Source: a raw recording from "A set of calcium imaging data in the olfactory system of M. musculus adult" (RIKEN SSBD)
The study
In vivo two-photon GCaMP imaging at several stages of the adult mouse olfactory system (sensory neurons, their axon terminals, mitral/tufted cells), comparing activity during nasal airflow and during odors at several dilutions.

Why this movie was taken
It is one trial of a concentration series with amyl acetate, ethyl hexanoate and no-odor blanks. The mouse is tracheotomized, with artificial sniffing (one cycle per 0.6 s, inferred). Mitral/tufted cells, probably their dendrites in glomeruli (inferred), express GCaMP3, brighter when calcium rises. Odor: ethyl hexanoate 1:300 (read from the file label). Stimulus times are not recorded; onset near 55 s is inferred from other trials of the series, and the odor's end is unknown. Both panels show the same 509 x 24 µm strip (0.66 µm per pixel, enlarged 3x). Top: fluorescence, lightly smoothed. Bottom: dF/F against the mean of 48-53 s, 4 µm blur: black no change, red +30%, yellow +80%, white +150% or more, blue -25%, cyan -50%. 207 frames, 0.106 s apart, each the mean of 3 scans, cover 48.0-69.8 s of a 73 s recording. No motion or bleaching correction, so drift can mimic signal. No structure is labeled.

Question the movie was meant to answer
Does fluorescence along the strip change around the inferred odor time, and if so where, when and in which direction?

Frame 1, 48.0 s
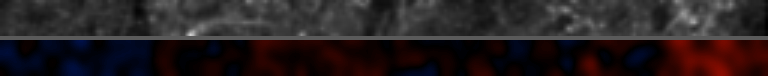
Mitral and tufted cells are the output neurons of the olfactory bulb, and here they are resting on airflow alone, about 7 s before the inferred odor onset. Each typically sends one apical dendrite into a single glomerulus, where axons of sensory neurons sharing one odorant receptor release glutamate onto it. Periglomerular and granule cells inhibit these neurons, so an odor can excite some glomerular channels and suppress others. Sensory neurons also respond to airflow itself, so bulb output neurons lock to the sniff rhythm even without odor [PMC7378796]. Ethyl hexanoate will test which channels depart from that background, and in which direction.

GCaMP3 shows mottled, fine-textured neuropil with a thin curved process and brighter clumps toward one end, which fits dendritic tufts in several neighbouring glomeruli separated by dimmer gaps, though no boundary is certain. A dim gap divides the clumped tissue into an inner clump block and the outermost tissue. Calcium is already uneven: the outermost tissue sits roughly 10% above its own baseline mean, while the opposite end is about level. Because the elevation fills a glomerulus-sized block, it is probably sniff-driven or spontaneous activity in one channel; a single frame cannot exclude drift. It cannot be an odor response if the inferred timing is right.

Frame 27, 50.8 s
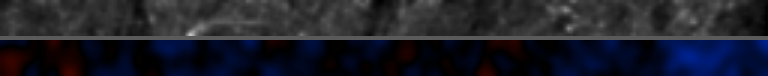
The glomerular channels are cycling around their baselines with the artificial sniff, with no lasting change, as expected more than 4 s before the inferred odor onset. Calcium in the outermost tissue peaks every 0.6 s, swinging from about 10% above to 10% below baseline: high at 48.6, 49.3 and 49.8 s, low at 48.4, 49.0 and 49.6 s, and low again at 50.8 s. The curved-process territory swings by about 5%, and the inner clumps and the opposite end by a few percent at the same rhythm.

The channels are not in step. The curved-process territory and inner clumps peak about 0.1 s after the outermost tissue, and the opposite end about 0.2 s after it. Rhythmic sensory input shaped by local inhibition would give each glomerulus its own phase. The mid-strip gap barely cycles and nothing shifts sideways, so movement of the whole tissue is an unlikely source; because a tracheotomized mouse breathes independently of the nasal airflow, an exact 0.6 s period points to the sniff. An odor response will have to outlast or exceed this rhythm.

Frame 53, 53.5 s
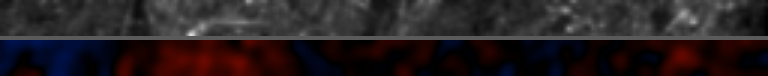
The output-neuron dendrites keep following the airflow, and no odor response has begun. The neuropil around the curved process rises and falls once per sniff, peaking about 5% above baseline near 51.1 and 51.7 s and again at 53.5 s, and dipping to about 7% below in the troughs between. The swing fills a territory about 150 µm wide between two dim gaps, which supports a single glomerulus or a closely coupled pair.

The outermost tissue swings roughly twice as far and reaches each peak about 0.1 s earlier, so the channels differ in strength and timing but share one clock. Different receptor input and different local inhibition could set both. Averaged over each sniff, every channel stays within a few percent of its baseline, which means the output neurons are neither building up nor adapting to airflow. The rise at 53.5 s is one more sniff peak rather than an early response.

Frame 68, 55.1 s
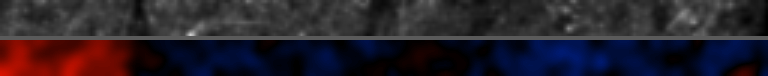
The output-neuron dendrites in the glomerular channel at the end opposite the bright clumps are now raising calcium, probably the first sign of the odor. Their GCaMP3 signal follows its usual small sniff cycle from about 6% below baseline at 54.6 s to 3% above at 54.8 s, and then jumps from baseline to about 16% up between 55.0 and 55.1 s, as the neuropil itself brightens. The rise stops at the dim gap about 85 µm in, while most tissue beyond lies at or slightly below baseline. That boundary fits one glomerulus receiving its own receptor-specific input, and is hard to explain by the whole tissue shifting.

The timing matches the inferred onset, and the size is about twice any swing this channel has made on airflow, but one moment cannot show that it lasts. The outermost tissue keeps its sniff cycle, high near 53.4, 54.0 and 54.6 s. Averaged over each sniff, the inner clumps and the curved-process territory sit 2-4% below baseline before the onset, too little to call suppression.

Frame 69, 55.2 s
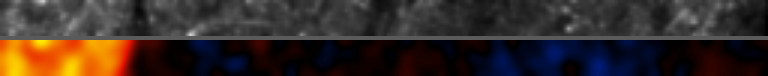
The output neurons of the end glomerulus are now strongly excited, and this is very probably the onset of the ethyl hexanoate response. Dendritic GCaMP3 climbs from roughly 16% to about 55% above baseline in 0.1 s, with parts of the tuft above 70%, far beyond every airflow swing seen so far; persistence is still untested.

The whole width of the channel rises together and stops sharply at the dim gap, while the curved-process territory next door stays near baseline. That fits sensory axons of one receptor type releasing glutamate almost together onto a shared set of tufts. Glutamate spillover and electrical coupling between sister dendrites, known from other work, could help synchronize them, with calcium probably entering through NMDA receptors and voltage-gated channels.

The other channels show neither excitation nor clear suppression yet: the inner clumps are about 4% below baseline, within their usual range.

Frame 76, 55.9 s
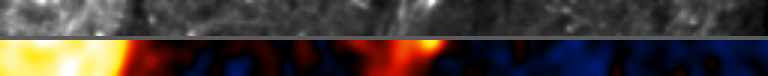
The output neurons of the end glomerulus are holding and building their excitation, so the response now passes the persistence test and is very probably driven by ethyl hexanoate. Dendritic calcium climbs in two steps: to about 90% above baseline at 55.3-55.4 s, a slight sag to 55.6 s, then about 120% at 55.8-55.9 s. The steps lie nearly one sniff apart, so a second inhalation probably delivered fresh glutamate before the GCaMP3 signal could fall.

A second group of processes joins about half a sniff to one sniff later. A narrow oblique band in the mid-strip dim gap, and a compact spot beside it, rise clearly from 55.7 s, averaging about 25% and 50% by 55.9 s. This tissue hardly cycled on airflow, so it stands out against a quiet background. Its shape suggests apical dendrites, or perhaps a tufted cell body, serving a glomerulus outside the strip, activated at longer latency.

The inner clumps stay about 4-7% below baseline through a whole sniff, with even their sniff peak remaining under it. That is a small decrease, possibly the start of suppression; the curved-process territory stays within its airflow range.

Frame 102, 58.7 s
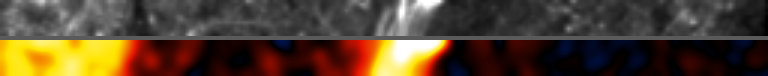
The two odor-activated groups of output-neuron processes now diverge: the end glomerulus eases from its peak while the mid-strip bundle keeps building. Dendritic calcium in the end glomerulus rides each sniff, swinging between about 115% and 75% above baseline around 56.5 s, while its sniff average sinks from about 105% near 56 s to 80% by 58 s. So each inhalation still delivers a glutamate pulse, onto a declining response. Receptor adaptation or inhibition, acting on the axon terminals or through periglomerular cells, could cause the decline.

The bundle pauses at about 25% until 56.4 s, then climbs in sniff-paced steps to about 110% on average, saturating the scale in its core by 58.3 s. Thin parallel processes brighten in place beside the compact spot, strengthening the apical-dendrite reading. In other bulbs, glutamate input to some glomeruli adapts while input to others facilitates over successive inhalations [PMC8059884], which could produce this contrast.

The inner clumps remain a few percent below baseline for about five sniffs after onset and recover near 58.2 s: probably a weak, transient suppression. The curved-process territory rises to 8-12% at its peaks from 57.8 s, and now peaks about 0.2 s later in the sniff than before the odor.

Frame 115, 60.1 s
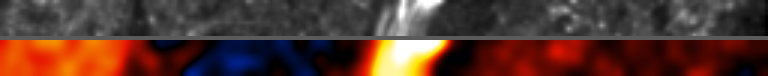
The output neurons of the end glomerulus are losing excitation while the mid-strip bundle stays strongly active, so the two odor responses separate further. Dendritic GCaMP3 in the end glomerulus sinks from about 80% above baseline at 58.7 s to about 45% at 60.1 s, across its whole width, and its sniff ripple shrinks. This is slow for free GCaMP3 decay, so the drive is probably weakening through sensory adaptation or presynaptic and periglomerular inhibition. The bundle holds at about 115% on average with unchanged borders, so odor offset need not be the cause, although its saturated core could hide a small decline.

The inner clump block, slightly suppressed after onset, is now rising: its sniff peaks reach about 8%, 11% and 13% at 58.9, 59.5 and 60.1-60.2 s, and its average climbs with them. This may be the start of a delayed excitation.

The curved-process territory peaks at 59.1 and 59.6 s, when the inner clumps are falling, whereas the two rose together before the odor. A whole-tissue movement would not reverse one channel's phase against its neighbours, so odor-recruited inhibition or altered input timing is more likely.

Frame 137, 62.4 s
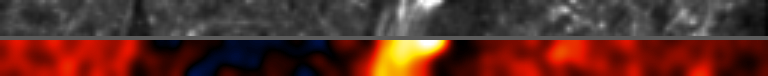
The output neurons behind both odor responses are now losing excitation. Dendritic calcium in the end glomerulus keeps falling, from about 45% to roughly 23% above baseline. The mid-strip bundle stays near its peak until about 61.2 s and then declines, most steeply after 62.2 s, from about 90% to 70% on average; the compact spot stays high. The shared decline could mean the odor has ended or cleared, but the end glomerulus began falling seconds earlier, so adaptation or inhibition probably contributed there. Recurrent excitation or persistent glutamate could explain the bundle's lag.

The inner clump block moves the other way. Its sniff average grows from about 12% to 19% above baseline, each sniff adds a peak near 17-21%, and the brightest clumps reach about 36%. The growth runs over several sniffs with the tissue steady in place, so a delayed excitation is more likely than drift; release from the earlier suppression or slowly facilitating input could cause it. The outermost tissue is also slightly raised around 61-62 s.

The curved-process territory stays within a few percent of baseline and continues to peak when the inner clumps are low.

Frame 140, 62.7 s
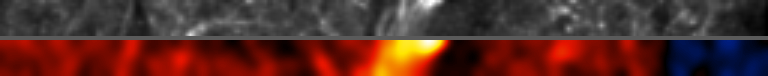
The end glomerulus and mid-strip bundle keep losing excitation, while the output neurons of the curved-process territory are suddenly recruited. Dendritic calcium in the end glomerulus slips from about 23% to 16% above baseline and the bundle from about 70% to 60%, with its compact spot still near 100%.

The curved-process territory climbs from baseline to about 15% above within 0.3 s, more than any of its earlier sniff swings, and fills the width between the two dim gaps. Coming as the two odor-excited groups fade, this may be a release from inhibition or an off-type response; the moment of odor offset is unknown, so neither can be confirmed.

The outermost tissue falls from about 13% above baseline to 6% below, while the inner clumps ease from about 21% to 16%. Both are in their normal descent between sniffs, the outermost leading by about 0.1 s as it did before the odor. The two therefore behave as neighbouring channels on one clock, divided at the dim gap, and no tilt of the tissue is needed to explain the exchange.

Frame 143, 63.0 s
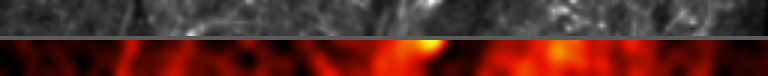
The output neurons behind both odor responses lose signal quickly, and the end glomerulus is now almost back at its airflow level. Its dendritic calcium falls from about 16% above baseline to 5%. The mid-strip bundle drops from about 60% to 35%, and its compact spot from about 100% to 63%, with their borders in place. Excitatory drive has probably weakened sharply, as odor clearance or continued inhibition would produce, leaving GCaMP3 to decay.

The curved-process territory peaks at about 19% above baseline at 62.8 s, its highest level so far, and eases to 12%. A thin process along the dim gap beside the end glomerulus and an oblique process farther along the territory stand out with it. This brief rise is larger than a sniff peak, so it probably marks a transient excitation as the odor responses end.

The inner clump block dips to about 11% at 62.8 s, then jumps to about 29%, the brightest clumps near 50%, while the outermost tissue returns to about 8% above baseline. Both are climbing on the next sniff, but the inner block's excitation keeps growing on top of it.

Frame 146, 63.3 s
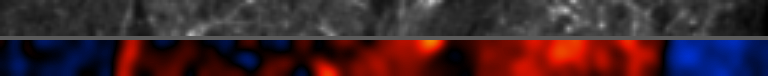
The end glomerulus has lost its odor-driven excitation, and the mid-strip bundle is approaching the same point. Dendritic calcium in the end glomerulus slips from slightly above baseline to about 4% below it by 63.3 s. It was equally low in earlier sniff troughs, so this is not yet post-odor inhibition. The bundle falls to about 18% and its compact spot from about 63% to 36%, with borders in place, as expected if drive has weakened and GCaMP3 is decaying. A thin process bordering the end glomerulus stays about 20% up while the glomerulus beside it falls, so it probably belongs to different cells.

The curved-process territory comes down from its brief rise, from about 12% to 5%.

The outermost tissue drops to about 13% below baseline, one sniff after its low at 62.7 s. The inner clump block peaks at about 34% at 63.1 s and eases to 21%, staying high through its own trough. The sharp step at the dim gap between them is what two glomeruli sharing a sniff but differing in excitation would show.

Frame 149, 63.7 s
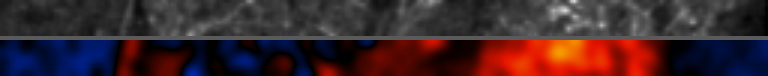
The bundle's output neurons continue losing odor-driven excitation, while the inner clump block responds to another sniff. In the mid-strip bundle, dendritic calcium eases to about 11% above baseline and the compact spot falls from about 36% to 18%, a smooth decline consistent with GCaMP3 decay after weakened drive. The end glomerulus settles evenly to about 7% below baseline, slightly lower than its airflow troughs. That could be the start of post-odor inhibition; less than a full sniff below baseline cannot tell.

The outermost tissue recovers from about 13% below baseline to near baseline by 63.6 s, then slips slightly. The inner clumps dip to about 19% at 63.5 s and climb to 31% by 63.7 s, with the brightest above 50%. They follow the same sniff about 0.1 s after the outermost tissue, as they did on airflow alone, but from a raised level.

The curved-process territory returns to baseline and becomes patchy: the curved process fades while the thin process along the gap and an oblique branch remain visible. Different cells of the territory may be switching off at different times, although a slight change of focus there is possible.

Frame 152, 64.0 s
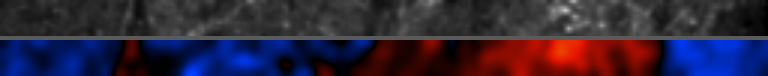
The airflow-driven channels descend between two sniffs, while the curved-process territory begins a decline of its own. The outermost tissue slides from about 4% to 17% below baseline, another low about 0.6 s after that at 63.3 s, which keeps to the sniff. The inner clump block eases from about 31% to 19% above baseline, still divided from the outer tissue at the same dim gap. Both are what a pause in sensory glutamate release with GCaMP3 decay would give.

The curved-process territory sinks from baseline to about 8% below without joining the sniff peak that the inner clumps have just shown. Its sniff rhythm is therefore weakening as its level falls, which fits output neurons losing their drive better than a shared movement.

The end glomerulus hardly changes, at about 8-9% below baseline. It has now been low and nearly flat for about one sniff, where it used to swing by several percent, so a single airflow trough is unlikely; mild post-odor inhibition is a better fit, though slow drift remains possible. The bundle fades to about 6% and its compact spot to 12%, as its odor response winds down.

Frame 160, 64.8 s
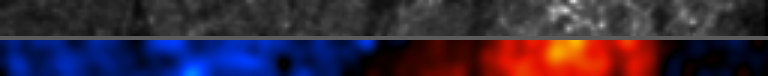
Two neighbouring channels fall silent while the clumped channels keep following the airflow. Output-neuron dendrites in the inner clump block peak at about 35% above baseline at 64.3 s, ease to 19% by 64.6 s and return to 31% at 64.8 s. The outermost tissue does the same around a lower level: nearly baseline at 64.2 s, 17% below at 64.5 s, near baseline again at 64.8 s.

The curved-process territory does not join. It sinks smoothly to about 13% below baseline, and its sniff swing almost disappears. The end glomerulus is equally flat, about 10-11% low. Loss of both the level and the rhythm, while tissue in the same image still cycles, points to a loss of airflow-driven excitation rather than a shared movement; slight local defocus may add to the fading of the curved process. In other bulbs, suppressed output-neuron calcium nearly always came with suppressed glutamate input, leaving little evidence for direct lateral inhibition as its source [PMC8059884], so reduced sensory release is one plausible cause.

The thin process along the gap loses its remaining rise. The mid-strip bundle and compact spot sink to about 2% and 7% above baseline, so the odor response is essentially over.

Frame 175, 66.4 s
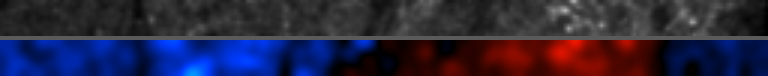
The output neurons that responded to ethyl hexanoate are no longer excited, and no second odor response appears. Dendritic calcium in the mid-strip bundle lies within a few percent of baseline. The end glomerulus stays about 12% below, now for some five sniffs, and the curved-process territory about 14%. Both are almost flat, with their sniff swing reduced to 1% or less. Bleaching would lower a channel without silencing its rhythm and would not spare the clumped tissue, so these two channels have probably lost their airflow drive, through reduced sensory release or inhibition. The silence is therefore not confined to the odor-excited glomerulus.

The outermost tissue keeps its sniff cycle without a break: low at 65.2, 65.8 and 66.4 s, high at 65.4 and 66.0 s. Its mean rises from about 7% below baseline to baseline, so its trough at 66.4 s is only about 6% deep.

The inner clump block rides the same sniffs, peaking near 34% at 65.5 s and 26% at 66.0 s and falling to about 14% in the trough at 66.4 s, so its late excitation is now fading.

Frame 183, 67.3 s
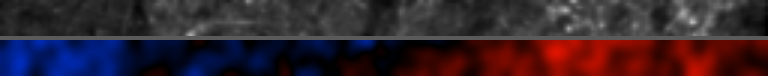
The curved-process territory starts to recover its airflow drive, while the outermost tissue continues its steady sniff cycle; there is no sign of a renewed odor response. From about 6% below baseline at 66.4 s, the outermost GCaMP3 jumps to 10% above in 0.1 s, slides to 8% below by 67.0 s, then reaches about 15% above by 67.2 s. The quick rise and slower fall, one sniff long, resemble a calcium transient in output-neuron dendrites after an airflow-driven glutamate pulse. The inner clump block follows 0.1 s later, with a peak of about 20% and then 16%, as its late excitation continues to fade.

The curved-process territory shows a small sniff bump near 66.7 s, falls back to about 14% below baseline, then rises within 0.2 s to about 3% below at 67.3 s. Rhythm and level return together, and the curved process reappears, which argues against bleaching and fits returning glutamate drive; some refocusing cannot be excluded.

The end glomerulus stays about 12-13% low and flat. Its neighbour's recovery makes a common cause less likely: either channel-specific post-odor inhibition lasts longer here, or this part of the strip has drifted.

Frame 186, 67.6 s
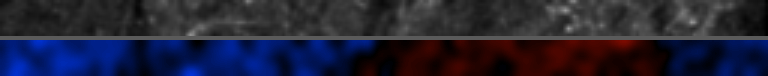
The output neurons of the airflow-driven channels enter another trough between sniffs, and nothing resembles a new odor response. In the outermost tissue, dendritic calcium falls from roughly 12% above baseline to 5% below within 0.3 s, about one sniff after its low at 67.0 s. The inner clump block declines from about 16% to 6% up and stays above baseline, so the two still separate at the dim gap between them. A pause in sensory glutamate release with GCaMP3 decay explains this, and a fall of this size has come with every sniff since before the odor.

The curved-process territory holds about 3% below baseline until 67.4 s, then eases to 8% below. This is a sniff trough rather than a relapse: the territory now falls with the inner clumps, about 0.1 s behind the outermost tissue, which is its timing from before the odor. Its airflow drive is therefore returning with its original phase.

The end glomerulus stays about 12-13% low without joining the cycle, leaving slow drift and mild post-odor inhibition unresolved. The mid-strip bundle remains near baseline.

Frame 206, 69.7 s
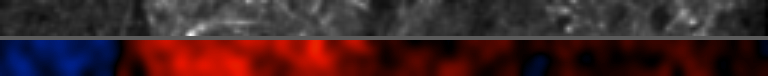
The output neurons of the curved-process territory regain a strong sniff rhythm, while the end glomerulus beside them stays quiet. The territory's GCaMP3 peaks grow from about 7% above baseline at 67.9 s to 15% at 68.5, 17% at 69.1 and 21% at 69.7 s, with rising troughs between. Its swing of about 8% either way now exceeds the 5% before the odor, so the recovery overshoots. The rise fills the tissue between the two dim gaps, and the curved process and the thin process along the gap brighten with it, as shared glomerular input would produce; refocusing may add to it. Recovery from depressed sensory release or fading inhibition could explain it; it comes too late to be odor onset.

The outermost tissue keeps cycling, high at 67.8, 68.3, 69.0 and 69.6 s, each time about 0.1 s before the curved-process territory, so the two are back in their airflow-only order. The inner clumps settle near baseline, showing their long elevation was reversible.

The end glomerulus remains about 11-13% low until a slight rise to 8% low at 69.7 s. With the neighbour raised and cycling, tissue-wide bleaching is excluded; post-odor inhibition or local drift remain.

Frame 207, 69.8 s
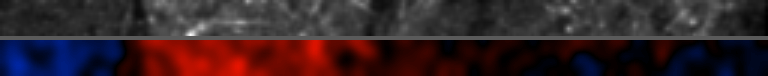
The output neurons of the curved-process territory begin to ease from their last sniff peak, and the system ends close to its airflow-only state. Over 0.1 s, their dendritic GCaMP3 slips from about 21% to 17% above baseline on average. The outermost tissue, which peaked slightly earlier, sinks from about 5% above baseline to 2% below. Falling drive between sniffs explains both, so this marks no new event.

The end glomerulus is still about 8% low, with little sniff rhythm. A no-odor trial of the same strip shows no such lasting low or loss of rhythm, so it is probably a consequence of the odor response, but a stronger dose of the same odor did not reproduce it in this channel, and local drift remains possible.

Over the whole trial, the end glomerulus responded to ethyl hexanoate within about a sniff and declined early, while the mid-strip bundle built up later and lasted longer. The inner clumps were weakly suppressed after onset and then excited for several seconds from about 59 s. The curved-process territory shifted its sniff timing, rose briefly near 62.8 s, fell silent from about 64.5 to 66.5 s, and recovered.

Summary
Sensory axons sharing one odorant receptor excite mitral and tufted cell dendrites within a glomerulus, while local interneurons shape that output. On airflow alone (48.0-55.0 s), GCaMP3 calcium followed the 0.6 s sniff in several channels, each with its own size and phase. From 55.1 s the end glomerulus was excited, reaching about 120% above baseline at 55.9 s. It rode each sniff while declining and was nearly back by 63.0 s. A mid-strip bundle, probably apical dendrites serving another glomerulus, joined at about 55.7 s, climbed in sniff-paced steps after 56.4 s to about 115% (over 150% in its core), and declined from about 61.2 s, mostly after 62.2 s, to near baseline by 64.8 s. The inner clumps dipped a few percent until about 58 s, then rose to sniff peaks of 35% near 64.3 s and settled by 69.7 s. The curved-process territory rose briefly at 62.8 s, went low and almost lost its sniff rhythm from about 64.5 to 66.5 s, then recovered to above its pre-odor swing.

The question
Largely answered. Fluorescence increases near the inferred odor time in two places: the end glomerulus from 55.1 s and the mid-strip bundle from 55.7 s, peaking near 58.5-60.1 s. A third, slower increase appears in the inner clumps from about 59 s. Their sharp borders, different time courses and stable position make drift unlikely, and a no-odor trial of the same strip shows none of them. At 1:100 the same three places rise in the same order, so ethyl hexanoate is very probably the cause, although stimulus times are unrecorded. Decreases are smaller: a weak dip of the inner clumps after onset (sniff averages 2-6% below baseline), seen at 1:100 but not in the blank; and later lows of about 10-15% in the end glomerulus and curved-process territory, absent from the blank but not reproduced at 1:100. The outermost tissue's few-percent dip after 55 s also occurs in the blank, so it is not evidence of an odor effect. Odor offset is unknown; in the amyl acetate trials of this series the main response falls away from about 61-62 s, when the bundle also declines here.

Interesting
1. The bundle outlasted the end glomerulus, and the inner clumps rose last. Adapting and facilitating glutamate input to different glomeruli is known from other work [PMC8059884] and could explain this; so could receptor affinity, recurrent excitation or release from inhibition. I am confident of the order, not its cause. Glutamate imaging with axon-terminal calcium, across dilutions, would separate these.

2. After the odor, two neighbouring channels lost both their level and their airflow rhythm (64.0-66.4 s) while the clumped tissue kept cycling; one recovered, the other had not by 69.8 s. I am fairly confident that airflow-driven activity fell, less so that inhibition caused it, because one trial shows it and slight local defocus may add. Repeats, a calcium-insensitive reference fluorophore and GABA receptor block would test it.

3. The curved-process territory shifted its sniff peak by about 0.2-0.3 s from about 57 s, while the outermost tissue and inner clumps kept theirs, and it returned to its original phase by 67.6 s. The blank shows no shift; the 1:100 trial shows a similar one. This suggests that an odor can change when, not only how strongly, output neurons fire within a sniff. Recording the airflow clock and spikes from these cells would test it.

